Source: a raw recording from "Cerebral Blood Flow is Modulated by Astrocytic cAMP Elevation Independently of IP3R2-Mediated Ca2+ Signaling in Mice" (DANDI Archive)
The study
Astrocytes wrap the brain's blood vessels. The authors ask whether raising astrocyte cAMP changes vessel diameter, and whether this needs calcium release through the IP3 receptor type 2. bPAC, a bacterial enzyme that makes cAMP under blue light, is expressed in mouse cortical astrocytes by AAV.

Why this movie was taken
It is one of many recordings, in awake or anaesthetised bPAC and control mice, following astrocyte calcium around a blue-light pulse. This is an awake male C57BL/6j bPAC mouse, about 10 weeks old. Somatosensory cortex is seen from above with a one-photon macroscope. Left: fluorescence of a red astrocyte calcium indicator (brighter when calcium rises); vessels are dark and single cells are not resolved. Right: smoothed brightness change from the first 14 s (mid-grey none, white brighter, black dimmer; ±80.6%). Blue light is on at 14.2-15.2 s; the even flash then is light leaking into the camera. The excerpt runs 0-89.4 s, 150 frames about 0.6 s apart, each averaging 3 raw frames. Contrast is fixed. Motion and bleaching are uncorrected; these and blood volume also alter brightness. Scale not recorded; the view may be rotated or mirrored.

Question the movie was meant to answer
Does the astrocyte calcium signal change after the blue-light pulse in a bPAC mouse, and if so when, where and in which direction?

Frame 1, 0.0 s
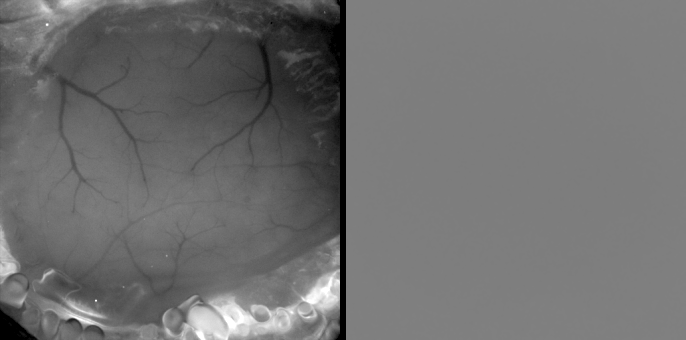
Astrocytes in this awake mouse's somatosensory cortex tile the tissue and press their endfeet against nearly every vessel, so they can sense neuromodulators and influence blood flow. Their calcium rises largely when Gq-coupled receptors, such as those for noradrenaline, drive IP3 to open IP3R2 channels on the endoplasmic reticulum; in awake mice, arousal or movement can trigger this across wide areas. cAMP is a separate messenger, normally made when Gs-coupled receptors activate adenylyl cyclase. Here, bPAC will bypass those receptors and make cAMP directly inside astrocytes under blue light, testing whether cAMP alone changes their calcium, through IP3R2 or otherwise.

At this moment bPAC has had no light pulse and the astrocytes are at baseline. The indicator gives a smooth glow across the exposed cortex, the pooled signal of many astrocytes and their processes, and the change map shows no region departing from its pre-pulse average. Blood carries no indicator and haemoglobin absorbs light, so the pial vessels stand out as dark branching trees. The two darkest, widening toward one edge of the window, are probably draining veins, while the paler, longer vessel crossing the opposite half may be an artery. A single frame cannot show whether calcium is fluctuating spontaneously.

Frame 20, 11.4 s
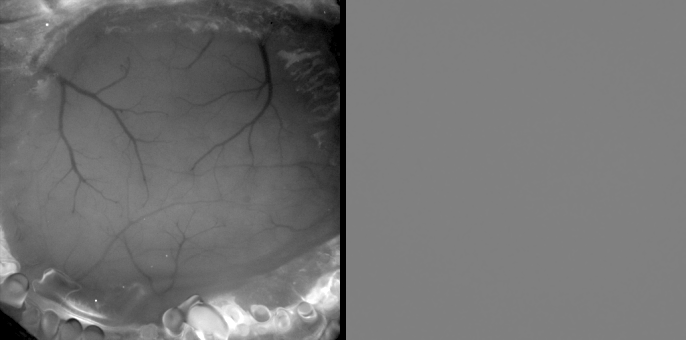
The astrocyte network stays at rest through these 11 seconds: the pooled calcium signal holds steady across the cortex and no region departs from its pre-pulse average. This awake mouse therefore shows no sign of the large, synchronous calcium surge that noradrenaline release can evoke during startle or locomotion, so Gq-IP3 drive is probably low or steady. Individual astrocytes may still be active. In other studies, brief calcium events in their fine processes occur asynchronously, and this view would average them away; the change map's wide range would also hide shifts of a few percent.

The pial veins and the paler vessel keep their courses and show no obvious change in width, so no large swing in vessel tone or blood volume is distorting the glow. bPAC has still had no blue light, leaving a quiet baseline against which a sizeable response would stand out.

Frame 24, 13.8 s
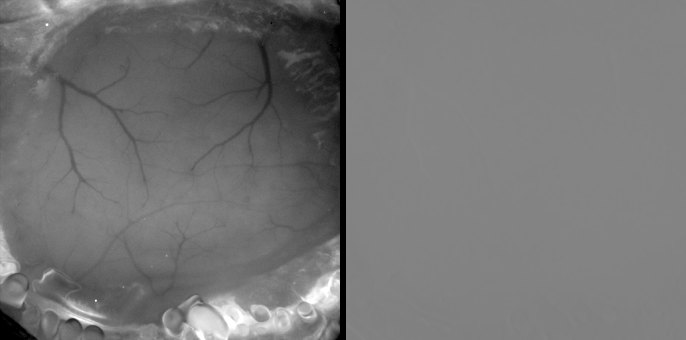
The astrocytes show no clear calcium response in the last moments before the pulse: their pooled signal stays close to baseline across the cortex, with no patch or wave standing out. bPAC has not yet had its full light pulse, so cAMP should still be near its resting level.

At the end of the interval, faint pale lines appear in the change map along the pial veins and near the window's cemented rim, while the veins keep their width. Because bone-fixed structures and vessels are both outlined, the mouse probably made a slight movement, rather than endfeet raising calcium or veins constricting. The very slight, even lightening is too small and uniform to read as calcium.

If the animal did move, arousal could matter. In other awake-mouse studies, locomotion or startle releases noradrenaline, and astrocyte calcium follows within seconds. A later rise might therefore have a behavioural contribution alongside any effect of cAMP.

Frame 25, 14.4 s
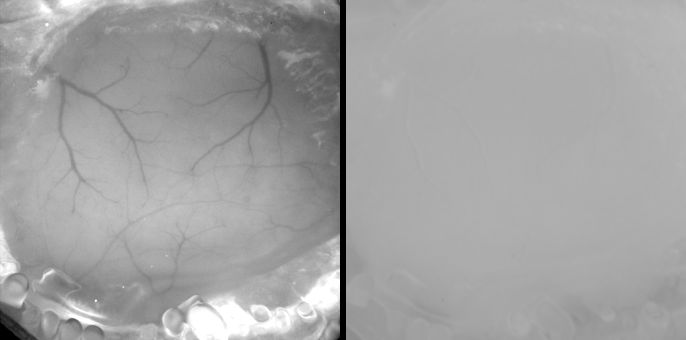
Blue light is now reaching the astrocytes, and bPAC is probably starting to convert their ATP into cAMP. In other work, its flavin-binding light sensor switches the cyclase on quickly, and activity then decays in the dark with a time constant of about 10 s (PMC8522238). cAMP could therefore keep building after the pulse, acting through PKA or Epac, and any calcium change may lag.

The astrocytes' calcium cannot be judged yet. The brightening covers cortex, veins and the cemented rim alike, by roughly 20-30%, which fits leaked light rather than a cellular response. The pial veins and the paler vessel show no clear change in width.

The pale vein outlines return more strongly. Stray light added over dark blood contributes, but the veins are also displaced slightly further than at 13.8 s, while the rim moves less. The mouse therefore does seem to be moving its head a little around light onset, so arousal remains a possible contributor to whatever follows.

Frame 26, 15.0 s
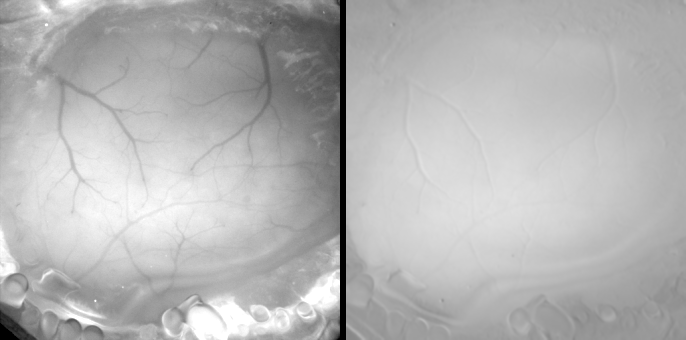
The astrocytes now appear to be raising their calcium, within about a second of blue-light onset and around the end of the pulse. The signal climbs well beyond the previous frame's even flash, and the excess is concentrated in exposed cortex rather than the cemented rim. It is strongest around the paler vessel and the fine vein tips, and weaker toward the veins' wide ends. Such a broad rise, with no travelling front, suggests many astrocytes responding together; bPAC-made cAMP may be driving it. In neurons, cAMP-gated currents driven by bPAC peak about 1.2 s after light onset (PMC8522238), so cAMP can build this fast.

Two other contributors remain possible. Some red indicators brighten under blue light without calcium; persistence after the pulse would help test this. Paired light and dark edges on rim and vessels also show a clear head movement, about three times the shift in the previous frame, so the flash may have startled the mouse and released noradrenaline. In one study, though, astrocyte calcium lagged locomotion by several seconds (PMC10278990).

The veins show no clear width change, so a vascular cause is unlikely.

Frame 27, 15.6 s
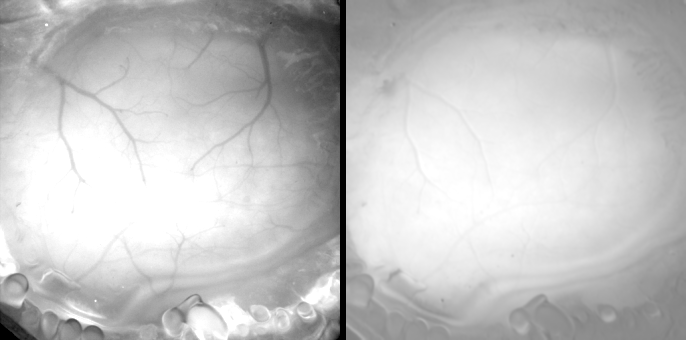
The astrocytes' calcium is still climbing steeply after the blue light has gone off, and the rise now spans nearly all the exposed cortex. The cemented rim has dimmed since the flash but stays about 15% above baseline, probably because glow from the cortex scatters into it. The cortex meanwhile stands 40-77% above baseline, so leaked light no longer explains the signal. The rise is largest around the paler vessel and vein tips, weaker toward the window's margins, and shows no travelling front. That fits many cells being triggered together rather than a wave passing between them.

Continued growth after the pulse also argues against direct brightening of the indicator as the sole cause: in purified R-GECO1, that effect decays with a half-life under 1 s once blue light ends (PMC3586699). bPAC's cAMP, still being made after light-off, is the likely driver. PKA can potentiate release through IP3R2, although cAMP alone does not open IP3 receptors (PMC5471599). The movie cannot show whether IP3R2 is involved, and startle-evoked noradrenaline could contribute.

The veins keep their width; the paler vessel is partly lost in saturated glow, so its apparent disappearance is not constriction.

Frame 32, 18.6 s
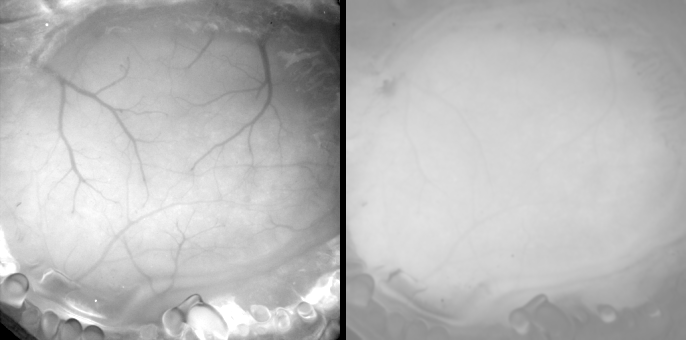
The astrocytes' calcium reaches its peak about a second after the blue light ends, near 16.2 s, then begins to fall while staying far above baseline. The peak clips the change map's top over central cortex, so its true height there is hidden. From 16.8 s the signal drops across nearly the whole window, without a retreating front, and the cortex evens out as the strong central excess fades. By 18.6 s central cortex is still about 55% above baseline.

Cells are now probably clearing calcium faster than they release it, through SERCA pumps into the endoplasmic reticulum and export across the plasma membrane, while release channels inactivate. Indicator unbinding also shapes the decline, and falling calcium does not mean cAMP has fallen. The late peak and persistence further weaken direct brightening of the indicator. Most of the tissue shift has reversed by 16.2 s, as after a brief startle, so noradrenaline remains possible.

The veins keep their width. The paler vessel reappears along its former course as the glow recedes, supporting saturation as the reason it vanished. It now looks about a tenth broader, and darker against its surroundings, than before the pulse, which fits a slight dilation and supports its being an artery.

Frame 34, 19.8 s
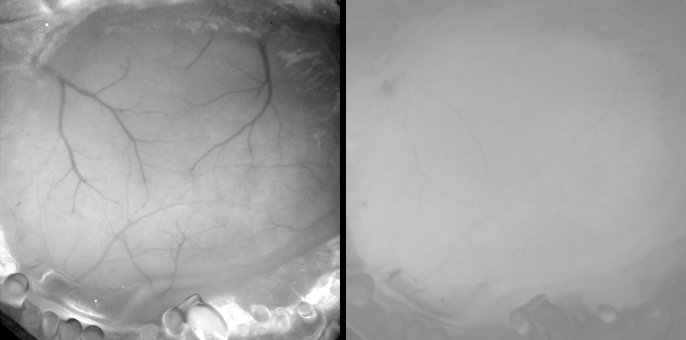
The astrocytes keep clearing calcium together, losing roughly a third of the remaining excess in 1.2 s. The signal fades steadily across the whole exposed cortex, with no retreating front, yet stays well above the pre-pulse level. The fall is slightly further along around the veins' wide ends than near the paler vessel, where the rise was strongest.

In other work bPAC activity decays over about 10 s after light-off (PMC8522238), so cAMP is probably still elevated while calcium drops. That would make the calcium response a transient rather than a readout of cAMP level: release channels may be inactivating or stores partly emptied while SERCA and plasma-membrane pumps restore resting calcium. A noradrenaline-evoked transient would also decay, so this does not settle the trigger.

The paler vessel stays about a tenth broader than before the pulse while the veins keep their width, so a small arterial dilation is probably under way. The extra blood could absorb some glow, but so large a drop is unlikely to be mainly haemoglobin.

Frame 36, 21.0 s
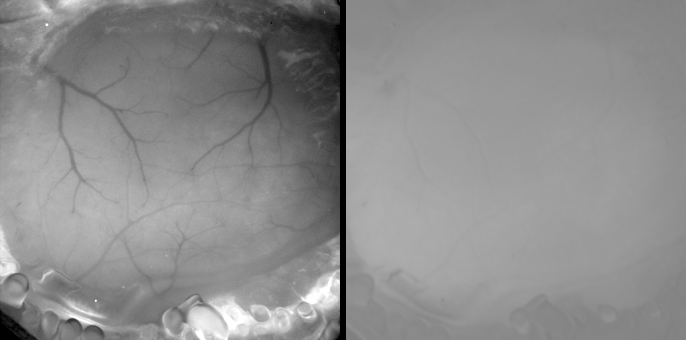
The astrocytes' calcium is falling faster in proportion to what remains: about 40-50% of the excess present at 19.8 s is gone 1.2 s later, against about a third in the previous interval. The signal is still above baseline across the exposed cortex. The decline now differs by place. Cortex between the two vein trees and around their wide ends is closest to resting level, while tissue near the paler vessel and toward the adjacent margin keeps more of its rise.

Simple first-order pumping would remove a constant share in each interval, so this steepening suggests that release is shutting off while SERCA and plasma-membrane pumps are still strongly engaged. It also leaves open an undershoot, if stores are depleted or clearance is enhanced, perhaps by cAMP signalling.

Growing blood volume could deepen the dimming through haemoglobin absorption. The paler vessel is still about 7-9% broader than before the pulse, although the veins are not, and capillary filling would be invisible here.

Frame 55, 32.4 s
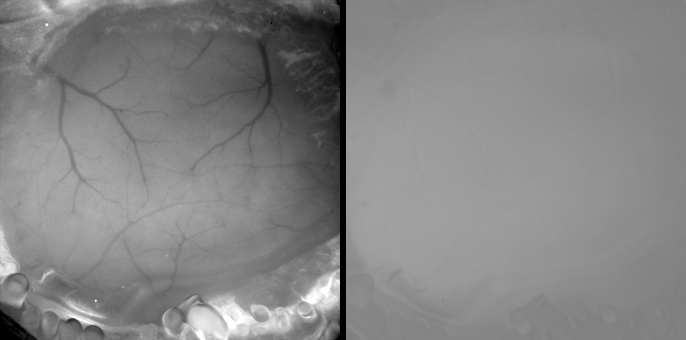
The astrocytes finish most of their calcium recovery by about 22.8 s, but they level off above rest: the signal stays roughly 12% above baseline in central cortex, and 4-7% around and between the vein trees. They then show a modest second rise across the exposed cortex. This peaks near 28.8 s, at about 20% centrally and far below the first response, and eases slightly by 32.4 s. The undershoot I raised earlier has not appeared so far.

The cemented rim changes less than the cortex, which argues against a simple change in illumination. The slower rebound could mean that stores refilled by SERCA are releasing calcium again while bPAC-made cAMP persists, or that calcium entry has increased. Late noradrenaline release is another possibility, since the mouse is awake, although the tissue does not shift during this rise.

A blood contribution is harder to exclude for so small a change. The paler vessel narrows back from its early widening but stays slightly broader and darker than before the pulse, so a passing rise in blood volume could have deepened the dip, and its partial reversal could mimic recovery. The veins keep their width.

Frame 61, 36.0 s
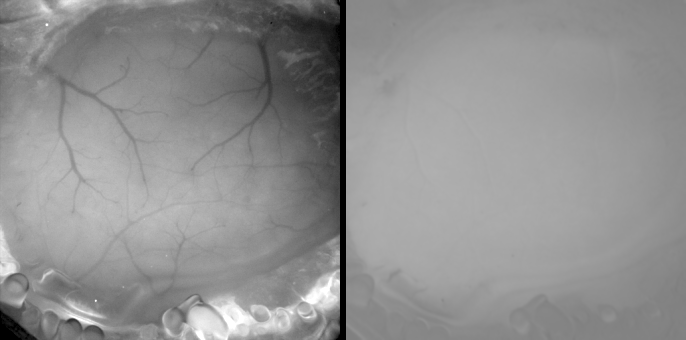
The astrocytes are raising their calcium again: after easing to a shallow low near 33 s, the pooled signal climbs across the exposed cortex, fastest in the last 0.6 s, and is still elevated at 36.0 s. The easing in the last note was therefore a pause rather than the end of the late phase. The cemented rim changes much less, and no front crosses the tissue, so many cells seem to be drifting up together. The climb takes about three seconds and stays far below the first, clipped response.

Repeated slow rises would fit cells cycling between release and store refilling, or renewed calcium entry, while bPAC-made cAMP lingers; a fresh bout of arousal in this awake mouse could do the same. Slow vasomotion, lowering blood volume and so absorption, could also contribute in principle. However, the paler vessel is not narrowing: it stays slightly broader than before the pulse, and the veins keep their width. A fall in blood volume is therefore an unlikely cause.

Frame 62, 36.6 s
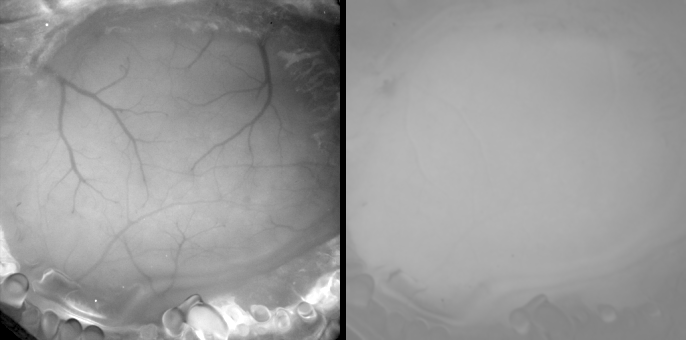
The astrocytes' late calcium rise is quickening: in 0.6 s the pooled signal takes a clear step up across the exposed cortex, after the gradual climb of the previous three seconds. The cemented rim changes much less and no front crosses the tissue, so cells across the window again seem to be driven together. The cortex between the two vein trees, among the first to recover, is rising too, so those astrocytes can respond again. The level remains well below the first, clipped response.

A steepening rise fits calcium release that feeds on itself, as when IP3 receptors on refilled stores are opened by the calcium they release. Lingering bPAC-made cAMP could favour this, but a new burst of arousal-linked noradrenaline would look the same. Slow vasomotion now explains the rise less well, because falling blood volume would usually brighten the tissue more gradually, and the veins and paler vessel show no clear narrowing.

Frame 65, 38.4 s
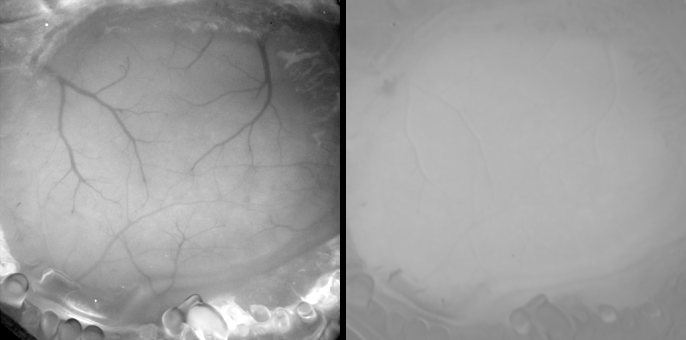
The astrocytes' late calcium rise reaches its crest and begins to turn: the pooled signal climbs further after 36.6 s, peaks at about 36% above baseline in central cortex at 37.2-37.8 s, and has already eased to 34% by 38.4 s. It remains less than half the first response. No sharp front crosses the tissue, but the cortex beyond one vein tree crests last, up to about a second after the centre. Clearance is probably starting to overtake release and entry. Lingering bPAC-made cAMP could have supported the rise.

Faint pale lines, some with dark partners, sharpen along the veins between 37.2 and 37.8 s and persist, while vein width shows no clear change. The brain has therefore shifted very slightly under the lens, rather than the veins constricting. If the mouse moved, arousal-linked noradrenaline becomes more plausible as a contributor to this phase. The calcium rise began more than two seconds before the shift, however, and nothing here records behaviour, so the trigger remains open.

The paler vessel widens again, by about 7% over its pre-pulse width, so a small arterial dilation may accompany this rise.

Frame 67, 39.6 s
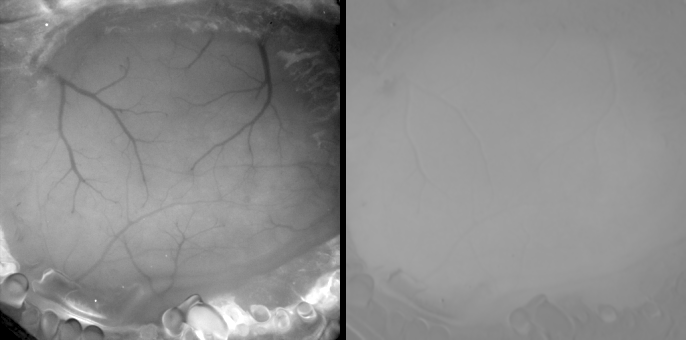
The astrocytes are ending their late calcium rise: the pooled signal loses about a fifth of its remaining excess by 39.0 s and nearly a third more by 39.6 s, so about half of the crest has gone in central cortex while the level stays above baseline. The exposed cortex dims with no retreating front while the rim changes much less. The cortex between the vein trees is again closer to rest than tissue near the paler vessel, as in the first recovery, and the margin beyond one vein tree, which crested last, lags in falling too.

Clearance by SERCA and plasma-membrane pumps now probably outpaces release and entry. A second rise and rapid fall fits slow cycling of release and refilling, perhaps while bPAC-made cAMP lingers, but a passing burst of arousal-linked noradrenaline would look similar.

The paler vessel is still several percent broader than before the pulse, though the veins are not, so extra blood in arteries and capillaries could deepen the dimming. The faint vein outlines persist unchanged as the signal falls, so the slight tissue shift has not reversed and is unlikely to explain the drop.

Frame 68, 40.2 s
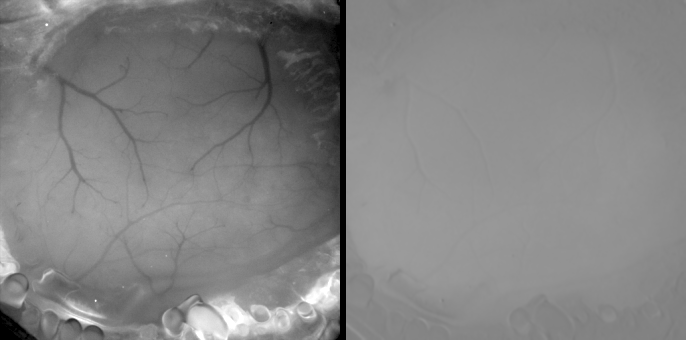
The astrocytes keep lowering their calcium together: the pooled signal loses about another third of its excess over this 0.6 s across the whole exposed cortex, with no retreating front. It remains modestly above the pre-pulse level, with the most excess still near the paler vessel and the adjacent margin. The decline is therefore more than a one-frame dip, and clearance through SERCA and plasma-membrane pumps probably still exceeds release and entry.

This late rise is ending much as the first response did, but from a far lower crest, so the brake on release or the speed of clearance may be similar in both. The trigger is not resolved: fading arousal-linked noradrenaline or slow store cycling under lingering bPAC-made cAMP would both fit.

The tissue keeps its slightly shifted position, so movement does not explain the fall. The veins keep their width and the paler vessel stays slightly broad, so extra blood could still add to the dimming.

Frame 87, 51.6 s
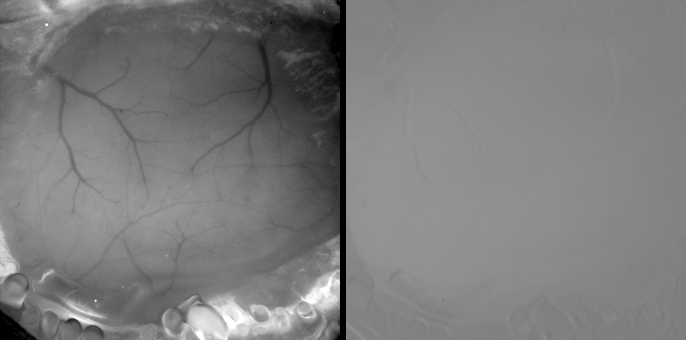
The astrocytes complete their second recovery: the pooled calcium signal falls to about 6-7% above its pre-pulse level in central cortex by 42-44 s, then stays low through 51.6 s apart from a slight lift near 50.4 s. An excess remains around the paler vessel and the neighbouring margin, while tissue near the wide end of one vein tree sits within 2% of rest at the low point. No undershoot appears, though uncorrected bleaching could mask or mimic a small shift.

The earlier late crests came roughly 9 s apart, yet no comparable third one appears here. That weakens my suggestion of regular store release and refilling, and fits a fading drive better. bPAC activity should itself be low by now, since it decays over about 10 s in the dark (PMC8522238), and cAMP may be declining; equally, a passing bout of arousal-linked noradrenaline may have ended. Calcium could also have adapted while cAMP remains high, since cAMP is not measured here.

The veins show no clear width change. The paler vessel has returned to within a few percent of its pre-pulse width but stays somewhat darker against its surroundings, so any remaining dilation is small.

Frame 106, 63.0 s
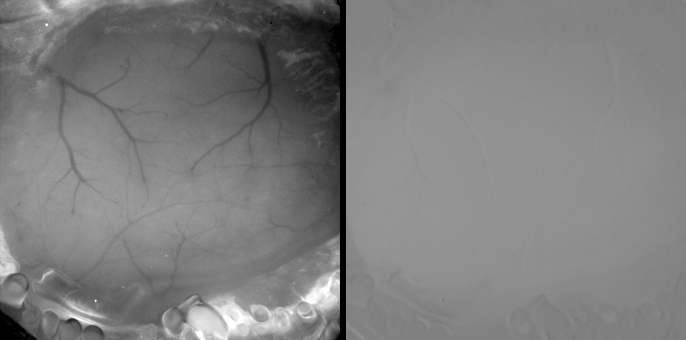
The astrocytes stay slightly active rather than at rest: pooled calcium hovers about 5-10% above its pre-pulse level in central cortex and makes small lifts and dips across the whole window. Lifts crest near 57.0 s and, more strongly, near 60.6 s, where the signal climbs from about 7% to nearly 16% and falls again within about two seconds. That step is about as large as the one that peaked near 28.8 s, though it starts from a lower level. The slightly brighter signal at 63.0 s belongs to this run of fluctuations.

The tissue does not shift with these lifts, so movement does not explain their brightness, although arousal can raise astrocyte calcium in a stationary mouse (PMC10089924). If bPAC's cAMP is still raised, it is no longer enough to drive a large calcium rise; cAMP may equally have been degraded by phosphodiesterases. The underlying excess could be residual calcium, ordinary awake-state activity or lingering cAMP. Bleaching alone would dim the signal, so it does not explain it.

Faint outlines persist along the veins without a clear width change, which fits a small lasting tissue shift better than constriction.

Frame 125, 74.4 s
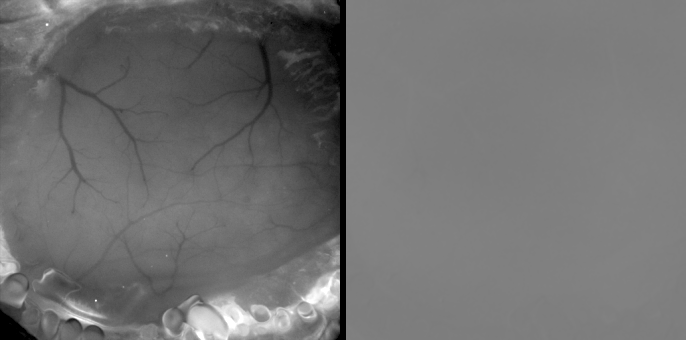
The astrocytes produce another clear late calcium rise. Pooled calcium first eases to about 5% above its pre-pulse level by 66.0-66.6 s, climbs from 67.8 s, crests at about 22% near 70.2-70.8 s, then falls to about rest by 74.4 s. The rim changes less and no sharp front appears, so cells are again driven nearly together, far below the first response. As in the rise at 37 s, the cortex beyond one vein tree crests up to about a second after the centre.

The tissue begins to move at 67.2 s, just as the rise starts, and has returned close to its original position by 70.2 s, so the vein outlines vanish. Movement coinciding with the onset makes arousal-linked noradrenaline the more likely driver here, some 55 s after the pulse, although lingering cAMP could have primed the cells.

The paler vessel widens again, by about 7% over its pre-pulse width, and then relaxes, while the veins keep their width. A small arterial dilation therefore seems to accompany this rise too, and the extra blood could contribute to the fall that follows. Tissue near the adjacent margin keeps its small excess longest.

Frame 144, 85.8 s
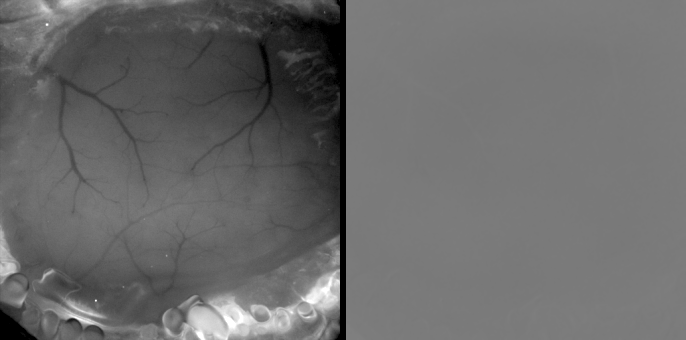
The astrocytes finish recovering from their latest late rise and stay quiet. By 76.2 s the pooled calcium signal has lost the small excess left near the paler vessel and adjacent margin, and it then sits just below its pre-pulse level across the cortex, by up to about 4%. Faint lifts near 79.8 and 83 s fade by 85.8 s, so neither is a new response.

Release and clearance are probably balanced near rest, and any remaining bPAC-made cAMP is not visibly raising calcium. Spent stores or faster pumping could lower calcium slightly below rest. However, the deficit is only a few percent and nearly even across the window, and the cemented rim sinks slowly by about 2% as well, so bleaching of the indicator probably explains much of it. It is therefore weak evidence for the undershoot I raised earlier.

The paler vessel returns to about its pre-pulse width and contrast by 77 s and the veins keep theirs, so extra arterial blood no longer explains the deficit, though capillary filling could add to it. The large response to the pulse has ended, but irregular late rises could still recur.

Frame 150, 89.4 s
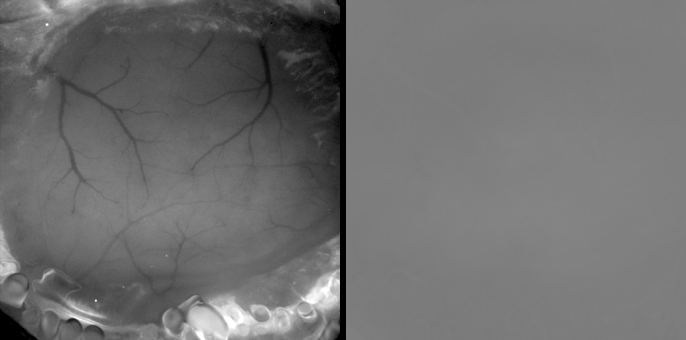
The astrocytes lift their pooled calcium slightly but stay near rest as the recording ends. The signal edges up from about 87 s and holds through 89.4 s, returning to about its pre-pulse level, or marginally above it around the paler vessel. It is no larger than the earlier small fluctuations. The cemented rim does not follow and stays about 2% below its starting level, so slow bleaching probably lowers the baseline while calcium, or blood volume, fluctuates above it.

The tissue holds its position and the vessels keep their pre-pulse widths, so neither movement nor a visible vascular change accompanies the lift.

Overall, these bPAC astrocytes raised calcium across nearly all the exposed cortex within about a second of light onset, peaked near 16.2 s and largely recovered by 22.8 s, leaving a small excess. The timing strongly links that rise to the pulse, but this recording alone cannot separate cAMP from startle, because the head moved around light onset, or show whether IP3R2 is needed. The weaker late rises are harder still to attribute, and at least one began together with movement.

